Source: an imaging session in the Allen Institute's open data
# A motor cortex neuron that fired most when it could earn nothing

For 18 minutes, one neuron in a mouse's motor cortex controlled a water spout. When the neuron was active during a trial, the spout moved toward the mouth. Neurons given this job usually become more active within minutes. This one did so only briefly. Its peaks on rewarded trials then shrank to less than half their early size, and most of its output came in six long episodes between trials, when firing only postponed the next chance to drink.

Its neighbours make the failure informative. A group of them answered the task as strongly at the end as at the start, and the conditioned neuron joined that group only loosely. In its long episodes it fired largely without them. Meanwhile the neighbours began each trial with a clear trace of whether the last had been rewarded, yet gave little hint of how the new one would end.

## The circuit and the task

The cells lay 125 micrometres deep in primary motor cortex, near the top of layer 2/3, in a female mouse almost a year old. Excitatory neurons in this layer combine sensory and long-range input, excite one another, and drive the output neurons of layer 5. Here they carried GCaMP6s, a slow calcium indicator that brightens when a cell fires. The experimenter followed 22 hand-picked outlines at about 19 images per second. Two were evidently the same cell, leaving the conditioned neuron and 20 neighbours. Activity is given as the percentage rise in fluorescence above each cell's quiet level.

Each trial began with the spout withdrawing and a tone sounding. The spout then stepped forward whenever the conditioned neuron's fluorescence exceeded a threshold, and faster the brighter the cell became. Eleven steps, or 6 millimetres, within ten seconds made a hit, and a lick then released water. The next trial could not start until the neuron had stayed below threshold for half a second. The mouse scored 40 hits in 70 trials. The same cells had been watched for 3.6 minutes at rest beforehand.

This session had an extra ingredient. After every trial, hit or miss, the rig scheduled a pulse of blue light lasting typically 2.3 seconds, during which the cells could not be seen. The records do not say what the light was meant to act on, or how much training the mouse had received.

The benchmark comes from other work. In ten mice on this task, Daie and colleagues (bioRxiv, 2026) found that the conditioned neuron's response grew 2.2-fold on average by trial 40, while most surrounding cells changed little.

## The conditioned neuron's bursts grew, then faded

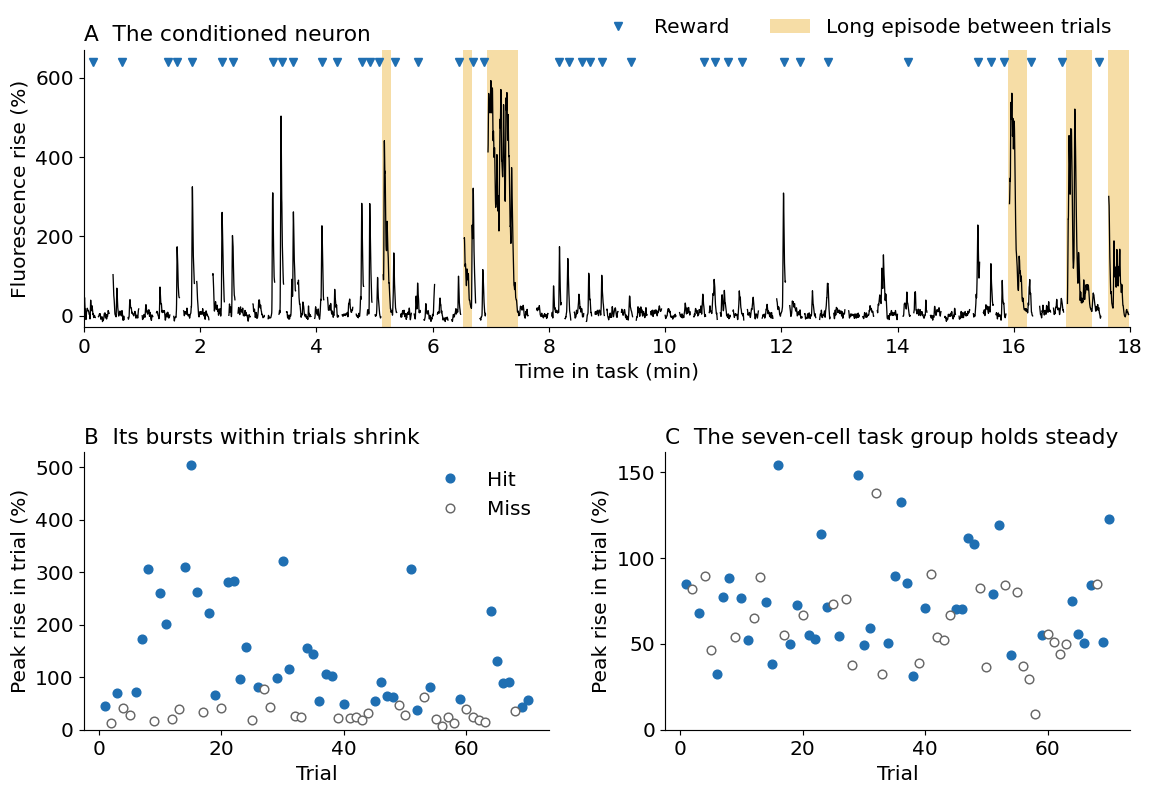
The neuron started promisingly. It produced no large burst, meaning a doubling of fluorescence, in the first six trials, and then produced one in 17 of the next 32. In the final 32 trials it managed three. Its mean activity during trials rose from 13% in the first ten to 24% in the next twenty, and ended back at 13%. Its median peak on hits fell from 166% in the first half of the session to 72% in the second (p = 0.001). Behaviour slipped less clearly. Hits went from 22 of 35 trials to 18 of 35, and the median time to bring the spout in lengthened from 3.8 to 6.6 seconds, neither change being statistically secure.

The cell had not bleached or drifted out of view. Its quiet fluorescence held steady, the tissue shifted only about 2 micrometres, and at minute 16 it reached 560% between trials, close to its session record of 590%. Nor had the whole circuit lost interest. Seven neighbours that act together during trials, here called the task group, had a median peak of 68% in the first half and 67% in the second.

What weakened was therefore this neuron's recruitment during trials. The early run of bursts may have been the beginning of learning that did not hold, or just a favourable spell. Falling thirst and the blue light are both possible reasons for the decline, and one session cannot choose between them.

## The spout moved even when the neuron was quiet

The threshold sat only 26% above the neuron's quiet level, low enough that one image in ten crossed it while the cell showed no clear activity. Run through an approximate copy of the spout's rule, this flicker alone delivered about seven of the eleven steps, although it finished the journey in fewer than 2% of simulated trials. Real misses agreed, with a median of 7.5 steps.

Small signals could thus decide a trial. Every large burst ended in a hit, but on 13 of the 40 hits the neuron's peak was no higher than the largest seen on a miss. Its resting activity, replayed through the spout's rule, would have won roughly 35 to 70% of trials, depending on how the rule, starting moments and baselines were matched. The rest period was short and that estimate is rough, but the actual 57% lies within it and is not evidence of skill.

This may help explain the fading. Large bursts did win sooner, in a median of 3.2 seconds against 6.9 for other hits. But if small bursts often earn the same water, and the spout creeps forward regardless, the feedback is a blurred guide to which cell matters. That is a guess about the cause; the leniency itself is measured.

## The task recruited a group that already existed

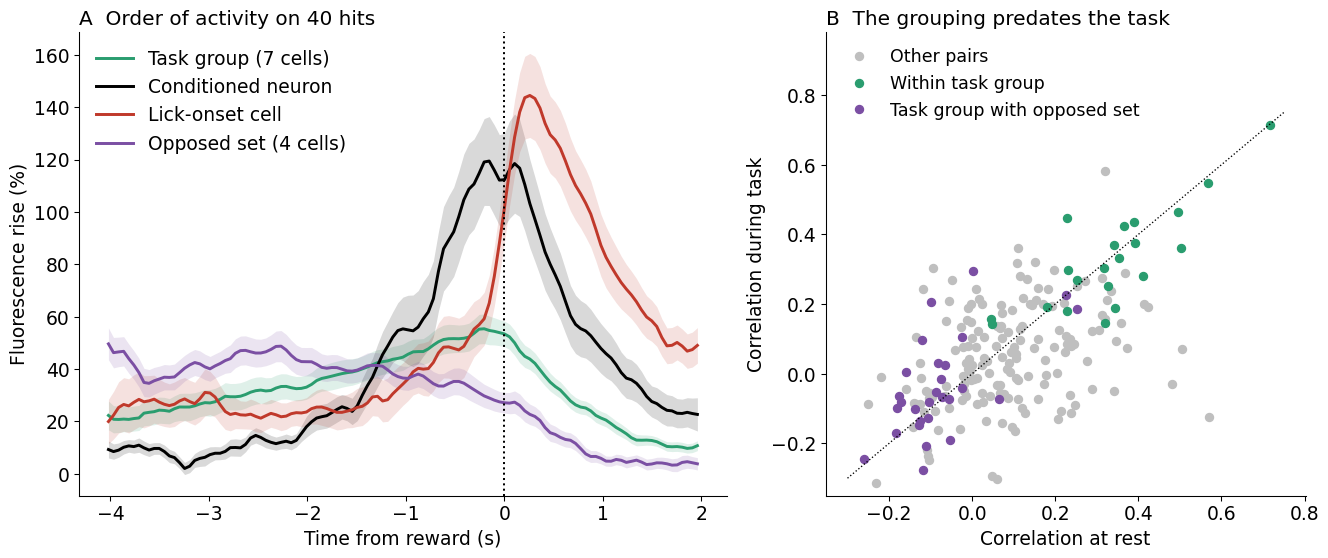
Most pairs of cells were nearly independent, with a median correlation of 0.06. Within the task group the average was 0.33. Although its members were picked from their behaviour during the task, they were just as tightly linked in the earlier rest period, at 0.34, a value reached by fewer than one in a thousand random sets of seven. The task did not tighten the group, but its mean activity went from 15% at rest to 28% during trials, about half of that gap reflecting a lower quiet level in the task.

The group rose within a second of the tone, mainly after hits, and reached 51% in the last second before reward, against 23% at matching times on misses. The combined activity of four other cells ran against the group's, correlating at −0.24 in trials and −0.25 at rest. This opposed set was a loose one: a single cell supplied most of the opposition, at −0.39 in trials, a second was weakly opposed and two were nearly independent of the group. The set grew more active as the session wore on, from 40% to 56%, and one member more than doubled.

Small displacements of the brain, the only available sign of body movement, rose with the task group (correlation 0.29) and fell with the opposed set (−0.21). The likely reading is that the group accompanies some movement or effort, and the opposed set prefers stillness. Movement is known to excite some motor cortex neurons and suppress others, as Schiemann and colleagues showed in layer 5 (Cell Reports, 2015). Image motion could contribute, but measured displacement accounted for at most about a quarter of any cell's variance, and 3% of the conditioned neuron's. A glow shared by all cells could explain only part of the grouping, since correlations of 0.20 to 0.27 remained without the signal common to the other neighbours.

The conditioned neuron was a loose associate of the group, correlating with it at 0.31 during trials. Averaged around reward, the group seems to lead and the neuron to follow, but single bursts do not support a simple relay. Just before a large burst the group was near its ordinary trial level, and it rose further mostly along with the burst. On 11 of the 30 misses the group peaked higher than on a typical hit, and the neuron still failed to deliver. The mouse may have been repeating a familiar effort that reached this particular cell unreliably.

## Drinking quietened almost everything

Once water arrived, the mouse licked about eight times a second and the local circuit fell quiet. Seventeen of the 20 neighbours declined reliably. Their overall mean, across all 20, dropped from 39% in the second before reward to 11% between 1.2 and 2 seconds after it, and a drop appeared on 39 of 40 hits. The task group and the opposed set went down together, so drinking was more than a swing from one to the other. It also came before the blue light, which cannot have caused it.

One cell stood out by bursting just then, peaking at about 145% a quarter of a second after reward. It looks like a reward cell, but six hits on which licking began one to three seconds early suggest otherwise. It responded at the first lick on four of them and at the water on only one. It probably marks the start of licking or first contact with the spout. A second cell rose more modestly and stayed up during drinking.

The neighbours were quieter during drinking than even at rest, when they averaged about 22%. The fall could reflect active inhibition or just the withdrawal of excitation, which a slow indicator cannot distinguish.

## Six long episodes held most of the neuron's output

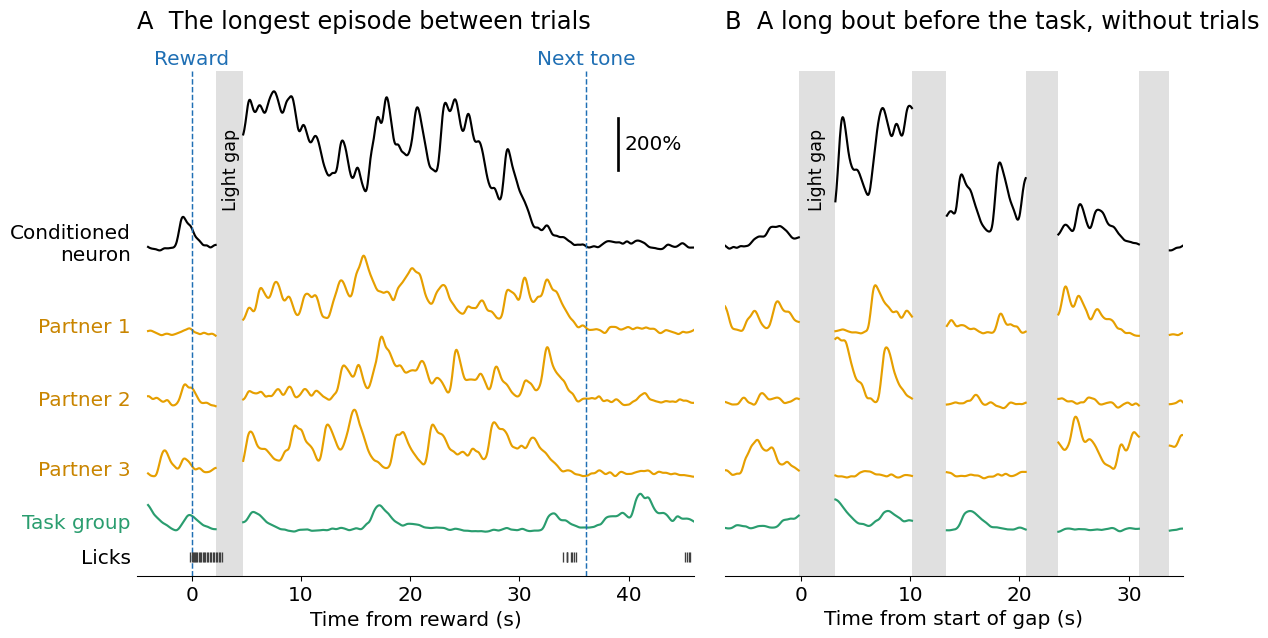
Six times, the conditioned neuron became active between trials and stayed active for 6 to 29 seconds, with peaks of 230 to 590%. These episodes filled 84 seconds, a tenth of the visible task time, yet contained 71% of all its fluorescence above the spout's threshold, half of that in the longest one. The periods when it could actually move the spout filled about 500 seconds and contained 12%. Each episode held up the task, stretching the usual half-second wait to between 8 and 31 seconds.

The rules exaggerate this contrast, because a burst ends a trial whereas activity between trials prolongs the interval. The episodes were not the tails of winning bursts, however, since the neuron was back near baseline each time before the light came on. In five of the six it had already doubled its fluorescence when the view returned. All six followed hits, but the link with reward is uncertain. A seventh long wait, involving a weaker rise with the task group active, followed a miss, and counting it leaves no secure difference (p = 0.2).

The neuron's companions changed too. During its bursts before reward, the task group averaged 54%. During the episodes the group averaged 13%, no more than in other intervals. The three neighbours that rose most averaged 89%, about twice their usual level between trials, and this partnership held in five of the six episodes. The partners may simply share the neuron's circumstances. One was just as active in ordinary intervals after hits. The other two, from the opposed set, averaged 96% in the episodes but also 66% during lulls in trials, when both the group and the neuron were quiet. At rest the three were no more active when the neuron fired than when it did not.

No licks were registered during the episodes, and the brain was stiller than usual, with a median displacement of 0.2 micrometres against 0.4. One guess is that the neuron belongs to a pattern for some quiet behaviour, such as a held posture or small mouth or paw movements. It needed neither water nor light to fire strongly. At rest it produced seven bouts of about 4 to 9 seconds, peaking at 230 to 490%, so the episodes may be an existing habit caught by the waiting rule.

Most episodes outlasted those resting bouts, though, and the light remains a suspect. In a block before the task with no trials but 15 similar gaps, presumably light pulses, the neuron's one long bout also took off during a gap, and lasted about 26 seconds. One in 15 is much the same rate as six in 70. In that bout the task group's activity doubled while the three partners' average did not rise, so sustained firing had no fixed company.

Whatever the trigger, the cell could be driven very hard, and its most sustained drive came in a setting that the task never rewarded.

## The last outcome coloured the next trial

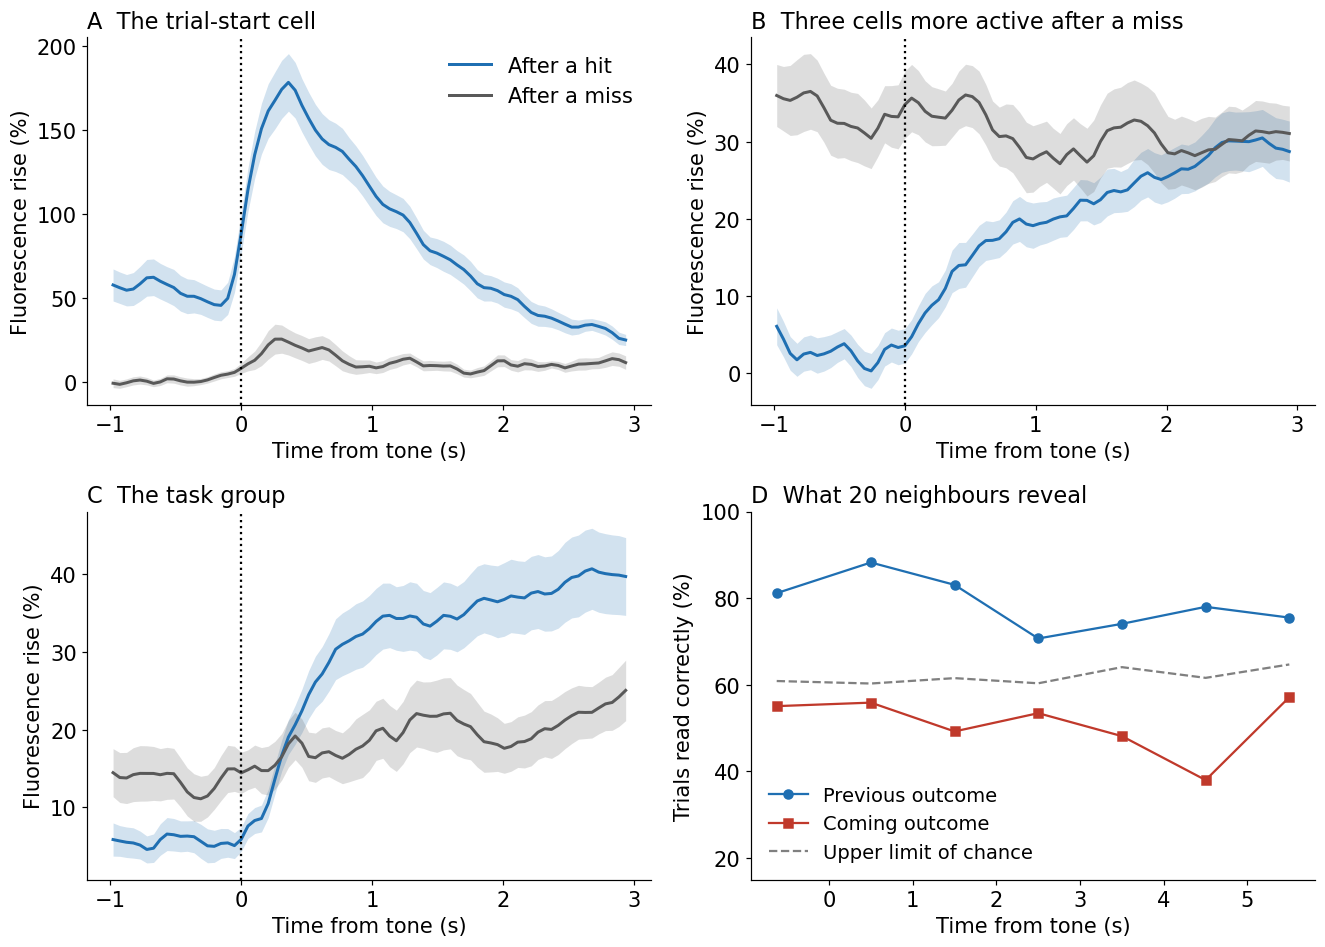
In the second before the tone, six of the 20 neighbours differed reliably according to how the previous trial had ended. Three were more active after a hit and three after a miss. By then a reward was typically seven seconds old, and the light pulse had come and gone.

The population's activity identified the previous outcome on 81% of held-out trials before the tone, 88% in the first second after it, and still 76% five to six seconds in, among trials that lasted that long. Chance reached at most about 60 to 65%. Over the same span the cells did not predict the coming outcome, scoring 38 to 57%. Continued licking was not the explanation, since accuracy before the tone was 84% on trials with no lick in the preceding two seconds.

The most striking cell responded sharply at trial start, but mainly after success. Its fluorescence climbed by 85 percentage points after a hit and by 16 after a miss, with a clear response on 30 of 39 trials against 6 of 30. It was halfway to its peak about 0.05 seconds after the tone, suspiciously fast for this indicator. The spout begins to withdraw 0.18 seconds before the tone, so withdrawal is the likelier trigger. The task group also started more vigorously after hits, climbing 22 points against 4, partly because it began lower. None of this bought much success: hits followed 59% of hits and 53% of misses.

Outcome signals in layer 2/3 of motor cortex, with a trace carried into the next trial in layer 5, have been reported in mice performing a movement task (Levy and colleagues, Neuron, 2020). The present signal need not be a stored memory. After a hit the mouse has just drunk and the spout is still by its face, so touch, posture and arousal may all differ. Even after misses that left the spout only one or two steps short, the trial-start cell climbed just 20 points. It therefore does not simply scale with the distance withdrawn, although it could be signalling a loss of contact.

## What this session suggests

The measurements come from 21 chosen cells in one mouse, uncorrected for fluorescence from surrounding fibres, so the proportions are not a census of layer 2/3. Within that sample, the circuit moved through recognisable conditions: a pre-existing group rose during trials, nearly everything subsided during drinking, and the interval afterwards bore the mark of the outcome.

The conditioned neuron fired briefly alongside the task group during trials, and at length without it in a few still pauses after the light, much as it had fired in bouts before the task began. A plausible lesson, untested here, is that an active neuron is not necessarily an easy one to train. What may matter more is whether its strongest inputs are engaged while the animal is trying, and whether the feedback is sharp enough to single them out.

